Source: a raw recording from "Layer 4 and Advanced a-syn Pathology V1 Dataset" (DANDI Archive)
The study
Alpha-synuclein preformed fibrils, which seed Lewy-like aggregates, were injected into mouse primary visual cortex (V1), and neuronal calcium was imaged there in living mice: layer 4 at 3-6 months after injection, and another mouse line at an advanced stage of pathology.

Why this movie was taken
It is one of many runs collected to follow V1 activity; nobody chose it for what it shows, and it may be uneventful. It is a spontaneous activity run in live Scnn1a-Cre:GCaMP8s mouse 1305, 3 months after injection; the file does not say whether this mouse got fibrils or was a control. Two-photon imaging of GCaMP8s, mainly in layer 4 excitatory neurons, which brightens when they fire and does not label aggregates. Left: fluorescence, fixed contrast. Right: same field, dF/F above each pixel's 30th percentile in this clip, 0% (black) to +121% (white); fine speckle is noise, embossed edges are tissue motion. The clip covers 0 to 59.6 s in 150 frames, each averaging 4 raw frames (10 Hz), so brief events are blurred. It is an excerpt (raw frames 2106-2705 of 3000), rigidly aligned, resized and smoothed. Scale not recorded; orientation may be rotated or mirrored.

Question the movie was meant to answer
Which cells in this field change in brightness during a spontaneous run, when, and how are any changes distributed in space and time?

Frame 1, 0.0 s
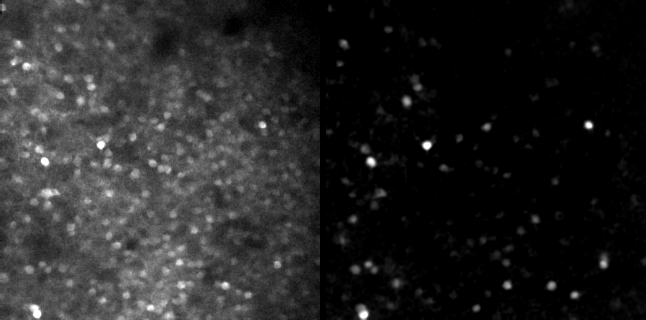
Layer 4 of mouse V1 is the main entry point for visual signals: its excitatory neurons receive input from the visual thalamus, excite one another, are held in check by local inhibitory cells, and pass activity on to layer 2/3. During spontaneous activity, thalamic and recurrent drive and shifts in arousal still make them fire. Spikes open voltage-gated calcium channels, and GCaMP8s in Scnn1a-Cre neurons brightens as it binds the calcium, then dims over hundreds of milliseconds as calcium is cleared. Seeded alpha-synuclein, normally a presynaptic protein, could disturb synapses and excitability, but this mouse's group is unknown and aggregates are unlabelled, so this run can show only firing patterns.

The network is already active, and sparsely so. Many somata are visible within a diffuse haze, probably neuropil plus out-of-focus cells, yet only a few neurons stand far above their own baselines: two left of centre, one isolated to the right and one at the lower edge. A few dozen others are modestly raised, scattered between silent neighbours, which argues against a field-wide wave at this moment. The dark patches are probably vessels or weakly labelled tissue. One frame cannot say whether these cells are starting, sustaining or ending a burst.

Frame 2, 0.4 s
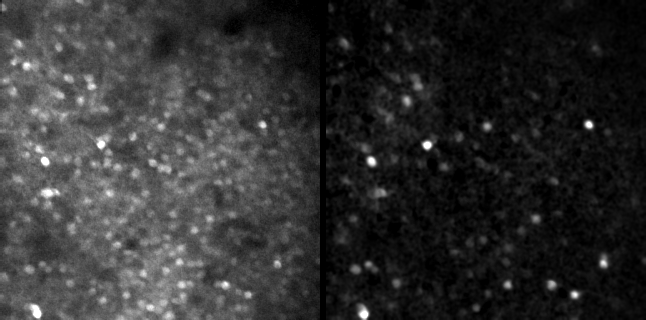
The same few neurons stay strongly active: the two left of centre, the isolated one to the right and the one at the lower edge all remain far above baseline. Continued spiking would do this, but so would slow clearance of a large calcium load, and the display clips at +121%, so a partial decline could be hidden. Other cells gain. A short row of neurons near the lower-right edge brightens, one of them nearly to the display limit's range, as does a pair at the upper left, probably through added spikes. Most modestly raised cells on the left hold, while only a couple at the left edge dim as if their firing had paused. A small cluster at the left shows a modest rise in raw fluorescence.

A faint, diffuse rise also spreads between the somata over nearly the whole field. It could be weak shared input to neuropil, with arousal or thalamic drive as possible sources, but a small focus or brightness shift would look similar. It has not recruited most cell bodies, so strong firing remains sparse.

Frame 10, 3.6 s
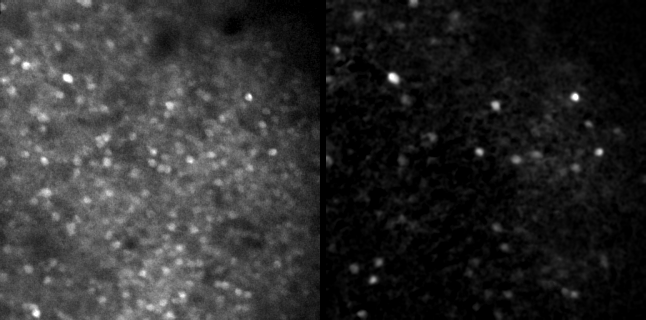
The active set turns over: the first strongly firing neurons fall quiet while others, far apart, take their place. The two cells left of centre fade at different rates, one mostly by 1.6 s and its neighbour more slowly. The isolated cell to the right rebounds slightly at 1.6 s, so it probably fired again before weakening, and the lower-edge cell declines too.

Two right-side neurons jump from silence at 0.8-1.2 s, the fastest onsets here and likely spike bursts. A cell above and left of the isolated neuron climbs steadily from 0.8-1.2 s. An upper-left neuron and two near the centre become bright by 3.2 s. These staggered, scattered onsets suggest separate bursts under mixed thalamic and recurrent drive, not a travelling wave.

Tissue motion smears the somata at 2.0-2.4 s. Afterwards the texture of quiet tissue does not return to that of the first second, so the imaged depth may have shifted slightly and part of the exchange could be cells leaving and entering the plane. The diffuse signal is strongest at 0.8 s, falls by 1.6 s, rebounds at 2.0 s with the motion and persists weakly to 3.6 s, which favours a focus contribution without excluding neuropil input.

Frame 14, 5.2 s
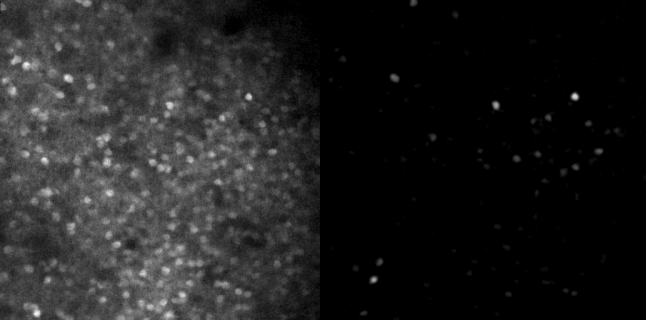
Layer 4 passes through a brief, local rise in activity and then quiets, with few new strong bursts. On the right side, between and below the already bright cells, several neighbouring neurons become modestly raised at 4.0-4.4 s and weaken by 5.2 s. A diffuse signal that had lingered longest around them is gone by 4.8 s. This pairing suggests a short episode of shared local input, thalamic or recurrent, that drove a few neurons to fire. However, the background falls across the whole field by 4.8 s, so a focus or brightness shift may contribute.

The strong cells follow separate courses. The lower of the two central neurons has largely faded by 4.4 s, consistent with a short burst and calcium clearance, while the upper one peaks near 4.4 s, probably from further spikes. The upper-left neuron declines steadily. The bright right-hand cell, which had climbed for about three seconds, peaks at 4.0 s and loses roughly a quarter of its signal by 5.2 s. That is slower than indicator decay alone, so its firing has probably slowed and not stopped, though a slow change in focus would also produce so smooth a rise and fall.

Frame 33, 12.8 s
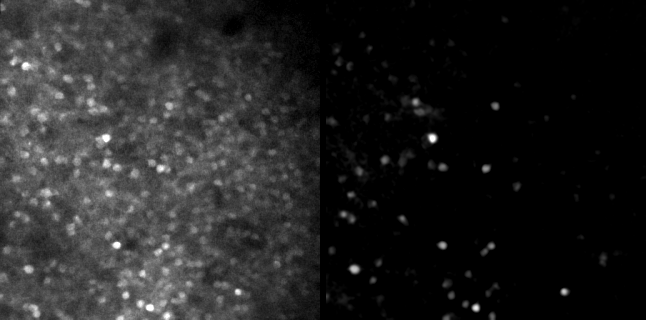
Activity in layer 4 shifts from the right side toward the left and lower field, where several neurons stay bright for seconds. The right-hand cell fades gradually to a low level by about 7.6 s, and its neighbours stay mostly quiet. A lower-left cell jumps at 5.6-6.0 s, dims by 8.8 s and peaks again at 11.6 s, which shows true repeated bursting. A neuron left of centre, barely raised at 5.2 s, rises within about a second from 6.0 s and is still bright at 12.8 s. Its fast start is a burst. The long plateau outlasts GCaMP8s decay and may be continued spiking, but clipping hides its shape.

A lower-central cell jumps by 8.4 s, and other lower-field neurons join up to 10.4 s, several near the lower edge. Many remain raised with smooth time courses. Meanwhile even the quiet tissue's texture changes slowly, so a gradual drift in depth could bring some of these cells into view or hold them there. Shared thalamic or recurrent drive could also favour this region, and the mixed timing shows no wavefront. Two short diffuse rises, at 8.4 s and around 10.4 s, could be neuropil input or focus shifts.

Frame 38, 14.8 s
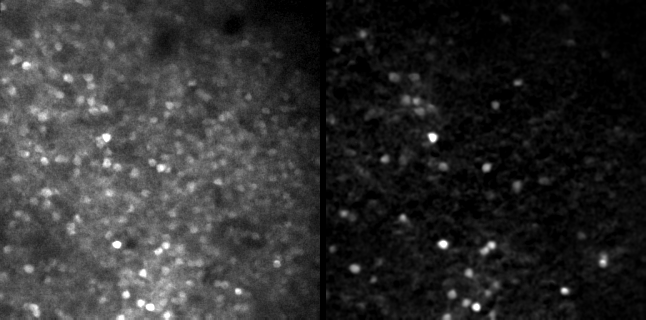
Layer 4 keeps its sustained activity in the left and lower field while other neurons join at different times. The strong neuron left of centre stays at or near the display limit, so it is probably still firing. A lower-central cell, moderately raised at 12.8 s, jumps by 13.2 s and stays bright to 14.8 s, suggesting renewed and then continued spiking. The lower-left cell that burst twice fades gradually, as expected if its firing slows and calcium is cleared. A neuron below and left of the strongest cell rises at 13.2-13.6 s and has lost about half of its signal by 14.8 s, a shorter episode.

At 14.4-14.8 s, an adjacent lower-central pair and a cell below it brighten, and two upper-left neurons become visible by 14.8 s. A far lower-right cell had been building since about 13.2 s. The late risers coincide with another diffuse rise, seen in the lower field at 14.4 s and nearly field-wide at 14.8 s. Shared input could link them, though a focus shift may contribute; the lower-left cell stays below its earlier level, which shows that recruitment remains selective.

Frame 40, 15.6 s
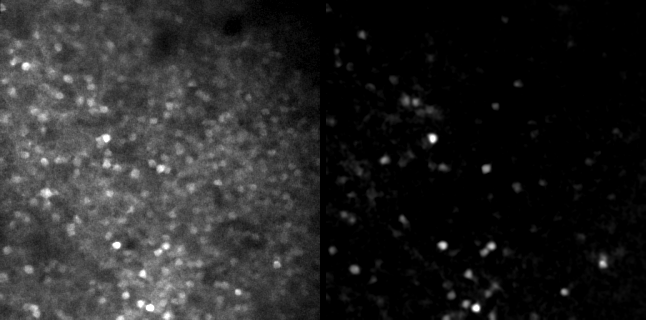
Layer 4 moves from recruiting cells to a partial decline: the late shared rise ends, few new strong bursts follow, and a small set of neurons stays active. The diffuse signal that covered nearly the whole field at 14.8 s is gone by 15.2 s, yet most bright somata outlast it. Their activity is therefore not just a background offset, although the quick drop still fits either brief neuropil input or a focus shift.

Individual cells then diverge. The strong neuron left of centre remains near the display limit, so it probably keeps spiking, as may the bright cell near the lower edge. The lower-central neuron dims stepwise, and the upper-left pair fades, one member almost completely by 15.6 s, consistent with slowed firing and calcium clearance. The adjacent lower-central pair dims only modestly. Of two lower-right neurons, one fades while the one above it stays raised, so even neighbours do not stop together.

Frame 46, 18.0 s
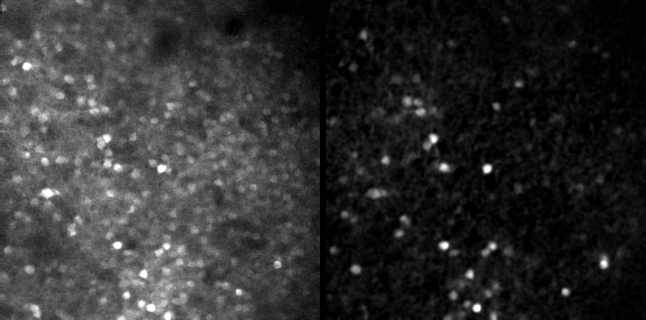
Layer 4 recruits a new, staggered set of neurons in the left and centre while much of the earlier set keeps going. A central neuron, only moderately raised at 16.0 s, jumps to the display limit by 16.4 s and stays near it to 18.0 s. So abrupt an onset suggests a spike burst, and the plateau suggests continued firing, though clipping hides its shape. Between it and the persistent neuron left of centre, another cell climbs more gradually from about 17.2 s, probably as further spikes add calcium. The cell touching that persistent neuron emerges from 16.4-16.8 s; it is the neuron that dominated this spot at 0.0 s, now active again beside a neighbour that replaced it in between. A left-side cell or close pair appears at 17.6 s.

Nearby somata thus join over more than a second without an ordered sweep, which fits partly shared local drive better than one synchronous volley. Weak diffuse rises at 16.4 and 18.0 s again cannot be separated from focus shifts. The bright lower-field and lower-right cells mostly persist, so the decline seen by 15.6 s was only partial and did not continue.

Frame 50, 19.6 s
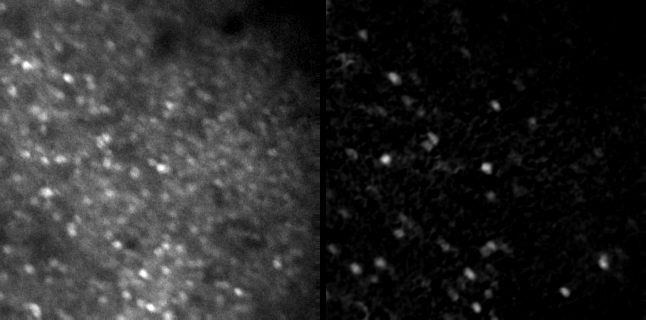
Layer 4 keeps exchanging active members: short episodes end while new neurons start nearby. The cell between the central neuron and the persistent one left of centre fades from 18.4 s and is nearly gone by 19.2 s. The left-side cell or pair fades even faster, and a lower-central neuron and an upper-left trio decline stepwise, as expected if spiking stops and calcium is cleared.

Meanwhile, a left-side neuron climbs from 18.0 s to the display limit by 18.8 s, probably through successive spikes. An upper-left cell becomes strong at 18.8 s, and a lower-left one emerges at 19.2 s. The cell touching the persistent neuron nearly matches it by 18.8 s, so they may share input, although signal spillover could contribute.

Somata smear diagonally at 19.2-19.6 s as the background darkens, so tissue motion or a focus shift may explain much of the late dimming, including that of the persistent and central neurons. The earlier fades and onsets are more secure and show scattered turnover, not a collective shutdown.

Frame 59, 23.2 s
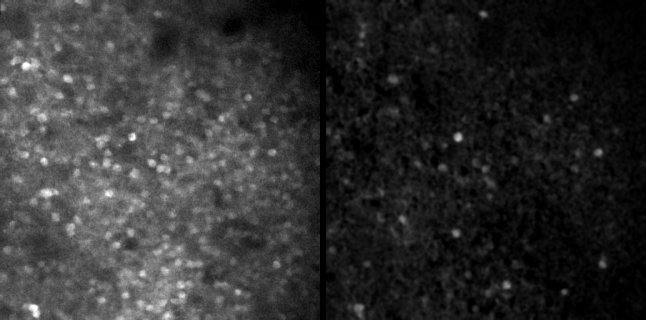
Layer 4 appears to pass from a busy phase to a quieter one, but tissue movement accompanies the change. The somata are sharp at 20.0 s, when the central and a lower-central neuron recover much of their signal, and smeared again at 20.4 s. The long-lasting bright cells of the left and lower field then fade together, including the persistent neuron left of centre, its touching neighbour and several near the lower edge. Over the same seconds the texture of quiet tissue also moves away from its earlier pattern and does not return. A shift in imaged depth probably removed some of these cells from view, so their loss is not secure evidence that they stopped spiking together.

Some cells still gain. A right-side pair is brightest at 20.4 s, and by 20.8 s the upper-left neuron is strong and two cells above it emerge, though motion may exaggerate these. The field-wide darkening at 22.0 s deepens the general dimming.

A lower-central cell visible from 21.6 s persists to 23.2 s. By then a neuron between the former persistent pair and the central cell is strongly active, with weaker cells at the top edge, right and lower field. Scattered recruitment thus continues, while the accompanying diffuse rise remains ambiguous.

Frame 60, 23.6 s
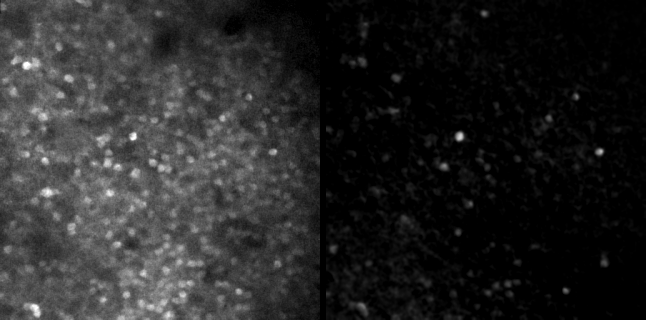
Layer 4 narrows to a few strongly active neurons as the brief diffuse rise ends. The neuron between the former persistent pair and the central cell stays bright, even slightly brighter, so it has probably kept spiking. A right-side cell also strengthens, and a weaker soma just below and left of the brightest neuron gains a little. These cells hold or rise while the background falls almost everywhere, so their activity is not a by-product of the diffuse signal.

Others decline: a lower-central neuron and a cell near the lower edge dim clearly, as expected if firing slows and calcium is cleared, though the falling background exaggerates the loss. The drop within 0.4 s again fits either the end of brief neuropil input or a focus change. Somata have also shifted slightly, so the faint new signals at the upper left and below centre are not secure onsets.

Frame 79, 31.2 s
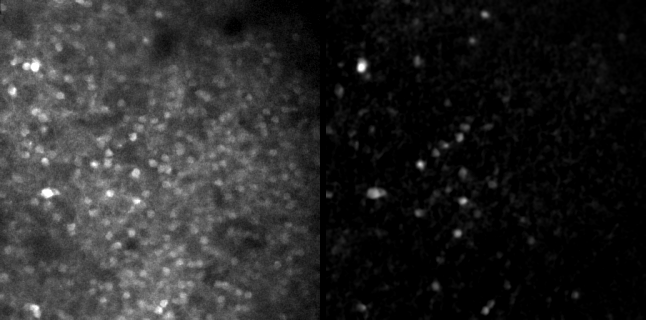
Strong signals in layer 4 shift to the left and centre while the right side goes quiet. The neuron that dominated at 23.6 s drops to a low level by 25.6 s, consistent with slowed spiking and calcium clearance, and the right-hand cell fades out by 28.8 s. Two others have short episodes: a lower-right cell is brightest at 24.8-25.2 s, and a neuron just left of centre peaks at 25.2 s and is weak by 26.0 s.

A left-side neuron jumps to near the display limit by 26.0 s, even as the background falls field-wide, so its burst is real. It dims through 27.2-28.0 s, recovers by 28.8-30.0 s and weakens again, which suggests repeated bursts. An upper-left neuron builds over about two seconds, is strong by 28.8 s, dips briefly near 29.6 s and returns, probably through continued firing.

Near the centre, a cell jumps at 26.8 s and declines after 28.0 s as another to its left takes over. From 28.8 s an oblique row of somata is modestly active together, with no visible sweep along it. Partly shared local input is plausible. However, the quiet tissue's texture keeps changing to about 28 s, so cells that strengthen slowly here may partly be drifting into the imaged plane; the abrupt single-cell jumps are safer signs of firing.

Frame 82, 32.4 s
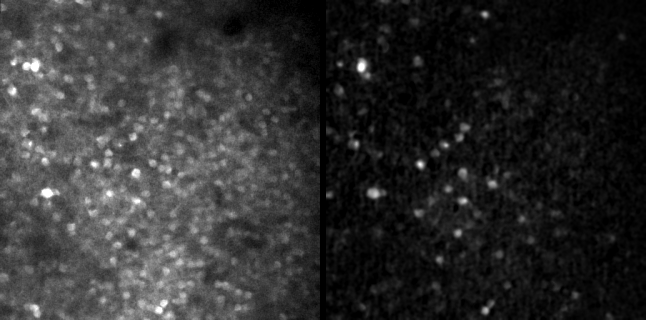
Layer 4 is gradually adding modestly active neurons around the centre while its strongest cells keep firing. The upper-left neuron stays at the display limit, so it is probably still spiking. In the oblique row, the cell at the lower-left end brightens through 32.0 s, the middle one by 31.6 s and the one at the upper-right end more gradually, while its inner neighbour barely changes. Even within this row, then, activity is not locked together or sweeping along it.

Just right of centre, one neuron climbs in steps from 31.2 to 32.4 s, as expected if successive spikes add calcium faster than it is cleared. A smaller neighbour to its left also rises, a left-side cell emerges by 32.0 s, and a lower-central one by 32.4 s. A diffuse rise builds over the central and lower field from 31.6 s and is nearly field-wide by 32.4 s. Shared neuropil input could be helping recruit these cells, but a focus shift could exaggerate the latest, weakest gains.

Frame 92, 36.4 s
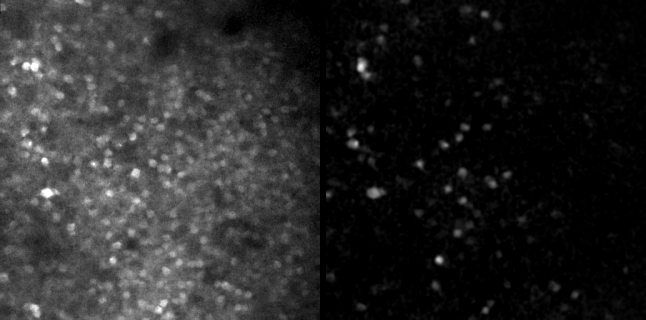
Layer 4 stays in a sparse, sustained state in the left and centre, with single cells joining or leaving while the right side remains nearly quiet. The diffuse rise of 32.4-32.8 s weakens by 33.2 s and weak rises recur at 34.0 and 34.8-35.2 s, yet the active somata do not rise and fall with it, so their activity did not depend on it.

The cell at the lower-left end of the oblique row holds to 33.6 s and then fades. The one at the upper-right end strengthens to 33.2-34.4 s and weakens later, so cells in the row again burst separately. A lower-central neuron climbs at 33.6-34.0 s and then holds to 36.4 s, probably through continued spiking. A left-side neuron, silent shortly before, jumps at 34.8-35.2 s, is dimmer at 35.6 s and nearly gone by 36.4 s, as expected for a brief burst followed by calcium clearance; it is one of the cells that dominated at 0.0 s.

The upper-left neuron stays at the display limit to 35.6 s, then dims slightly. Because the background also falls at 36.4 s, this is only weak evidence that its firing has slowed.

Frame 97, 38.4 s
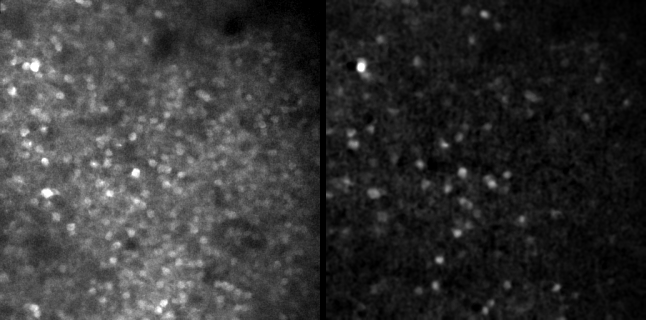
Layer 4 keeps much the same sparse set of neurons active, with small rises and falls rather than broad new recruitment. The upper-left neuron regains strength at 36.8 s and stays near the display limit, so the slight dimming at 36.4 s was not the end of its firing.

In the oblique row, the middle and lower-left-end cells brighten together at 36.8 s and weaken from 37.6 s, consistent with brief extra spiking and calcium clearance. This fits shared input to part of the row, though a weak background rise adds a little. A left-side neuron peaks later, at 37.6-38.0 s, and the lower-central neuron fades gradually, probably as its firing slows. At 38.4 s a left-edge cell that was silent at 38.0 s brightens abruptly, by about half in raw fluorescence, as a fresh spike burst would.

By 38.4 s the diffuse signal rises nearly field-wide while several somata lose signal, including the row's upper-right end. The soma beside the bright upper-left neuron drops below its own baseline from 38.0 s, and the tissue shifts slightly then, so a focus change probably contributes; those last dimmings are not secure evidence of reduced firing.

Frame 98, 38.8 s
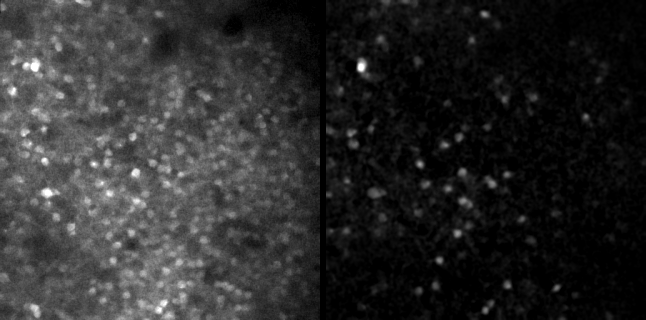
Layer 4 keeps the same sparse set of neurons active as the diffuse rise ends, with almost no strong recruitment. The background falls nearly everywhere within 0.4 s, yet the upper-left neuron stays near the display limit and most modestly active somata in the left and centre remain visible, so their calcium signals do not depend on it. This drop still fits either the end of brief neuropil input or a focus change.

The left-edge cell that had just brightened keeps most of its signal, as expected while its calcium is cleared. In the oblique row, the lower-left-end cell gains slightly and the one inside the upper-right end holds despite the darker background, while the middle cell weakens a little and the upper-right end remains faint. The soma beside the bright upper-left neuron falls slightly further, so its loss was not just contrast against the diffuse rise. An adjacent pair below the centre brightens modestly, possibly from a few added spikes. A broad left-side soma dims, but the falling background could account for much of that.

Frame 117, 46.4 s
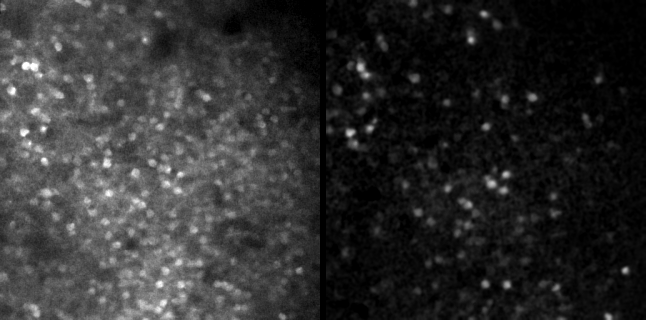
Layer 4 exchanges several of its strong members over these seconds while total activity stays sparse, though more cells are modestly raised than earlier. The upper-left neuron, at or near the display limit for most of the time since about 28.8 s, holds there to 45.2 s and falls to a modest level by 46.4 s. Nearby cells hold or gain, so its firing has probably slowed at last.

Two left-side neurons burst briefly and almost together: one jumps at 41.2 s, the other at 41.6-42.0 s, and both have mostly faded by 43.2 s. The second is the cell that burst at 35.2 s, so it is firing intermittently. The oblique row ends piecemeal: the middle cell has lost a third or more by 42.4 s, while both end cells fade from 44.0 s. A neuron beyond its upper-right end rises from 41.2 s and persists. The broad left-side soma dims steadily and is dark by 43.2 s.

A compact group right of centre strengthens, with a third member clear by 44.0 s; shared recurrent input is plausible. A far lower-right neuron emerges by 41.2 s and stays active, but the lower-edge cell below it swells over about three seconds, peaks near 42.4 s and declines as smoothly, which fits slowly changing firing or drift through the imaged plane. A left-side cell and one near the top brighten late. These distant, staggered changes again show selective turnover, not a wave.

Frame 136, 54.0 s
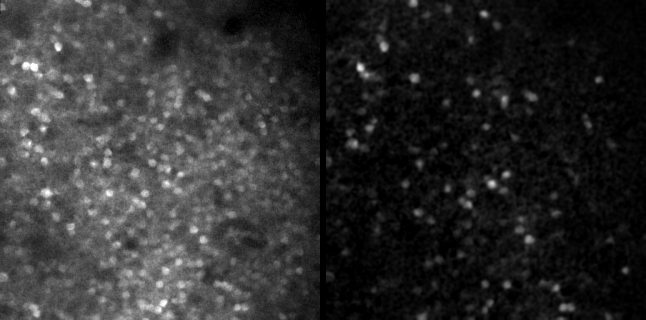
Layer 4 again swaps some members while keeping a sparse, mostly left and central active set. The left-side cell that had brightened late peaks near 46.8-47.2 s, rises again briefly at 48.4 s and drops to a faint level by 50.4 s, while the one near the top fades by 47.6 s, both consistent with short bursts followed by calcium clearance. The far lower-right neuron and the lower-edge cell below it decline slowly, probably as firing tapers off or the tissue drifts.

Other cells join at different times. A neuron between centre and top strengthens from 48.8 s and stays active after 50.4 s, and an upper-left one rises by 51.6 s and holds. A lower-central cell appears only at 54.0 s. Another upper-left cell nearly disappears, then recovers from 52.8 s, which suggests renewed firing.

The brightest upper-left neuron peaks at 50.4 and 52.8 s with a dip between. Repeated bursts could do this, but the background rises during the dip, so a focus shift may contribute. The compact group right of centre persists unevenly: one member weakens while its main cell stays bright, so any shared input does not lock them together.

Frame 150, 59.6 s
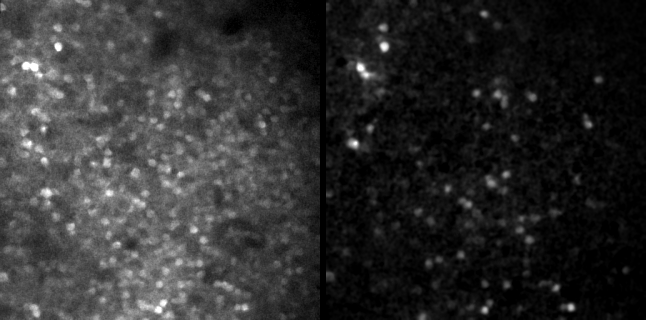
Layer 4 ends the clip in the same sparse regime, with strong firing concentrating in a few upper-left and left-side neurons as several central cells weaken. An upper-left soma climbs to near the display limit by 56.0-56.8 s and is still bright at 59.6 s, probably through continued spiking. The brightest cell below and left of it persists, and its touching neighbour gains unevenly, though spillover could contribute.

A neuron near the lower-right edge jumps to the display limit between 56.0 and 56.4 s, stays bright to 58.0 s and is weaker by 58.8 s, consistent with a burst followed by calcium clearance. Two left-side neurons also fire intermittently: one peaks at 55.6, 58.0 and 59.6 s, and its neighbour only near 58.0 s. An upper-left cell to the right of the bright group fades early, and the main cell of the compact group right of centre declines more gradually.

Background is lowest at 58.8 s and recovers by 59.6 s. The left-side cell gains much more than its surroundings over those frames, so its last rise is probably real firing, even if the recovery adds a little. Turnover remains scattered, without a wave.

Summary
Layer 4 excitatory neurons combine thalamic and recurrent input, limited by local inhibition. Spiking admits calcium, which GCaMP8s reports. At every moment only a small share of somata was strongly bright, but the set changed in three broad blocks. At 0.0 s four distant neurons dominated, and most had weakened by 3.6 s. From about 6 to 19 s left and lower-field neurons stayed bright, with many more at 14.8-18.8 s. Most faded together between 19 and 22 s, leaving very few at 24-26.4 s. From about 28 s a third set built up, led by an upper-left neuron near the display limit for most of 28.8-45.2 s, alongside a modestly active oblique row that broke up piecemeal. More cells were modestly raised after 37 s, and upper-left and left-side neurons dominated at 59.6 s. The block changes coincide with tissue motion at 2.0-2.4 and 19.2-20.4 s and with lasting change in the texture of quiet tissue, so a drift in imaged depth probably contributes. Within blocks, abrupt single-cell rises lasting a second or two are the clearest sign of spiking.

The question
Partly answered. Scattered somata changed at different times, mostly in the left, centre and lower field. Secure onsets include two right-side cells by 1.2 s, a lower-left cell at 6.0 and 11.6 s, the central neuron by 16.4 s, the left-side burst by 26.0 s against a falling background, left-side bursts at 35.2 and 41.2-42.0 s, and a lower-right jump at 56.4 s. Some neighbours were active together, but no travelling wave or burst shared by most cells was visible. Slow rises, long plateaus and the collective fade at 19-22 s cannot be assigned to firing alone. In other work, imaging depth in mouse V1 shifts by up to 5-8 µm when the animal runs, although whole somata change less than small structures (PMC7318612). Diffuse rises, as at 14.8, 32.4 and 38.4 s, cannot be separated from focus shifts. Clipping hides peaks, and averaging blurs spike timing. The movie cannot show the effect of fibrils.

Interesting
1. Two touching somata left of centre alternated: one bright at 0.0 s, its neighbour from 6 to 19 s, and both together at 18.8 s. They could be neurons with different inputs, or cells at slightly different depths seen as the tissue drifted. The alternation is clear, its cause is not. Imaging several planes with a calcium-insensitive red marker, plus pupil and running measurements, would tell.

2. The upper-left neuron stayed bright for about 16 s, weakened by 46.4 s, then became strong again by 49.6-50.4 s. A soma beside it is bright in raw fluorescence throughout, yet gains little dF/F until a moderate rise near 56.4 s. The first could have persistent recurrent drive, altered excitability or favourable depth; the second could have high resting calcium, steady firing hidden by the baseline, or high GCaMP expression. Confidence in the contrast is moderate. Targeted electrical recording and later staining for aggregates and nuclear GCaMP could separate these.

3. Diffuse rises recurred, several ending within 0.4-0.8 s while bright somata persisted. They could be shared thalamic or arousal-linked input to neuropil. Confidence is low because focus shifts look similar. The red marker, thalamic axon imaging and pupil tracking would test this.

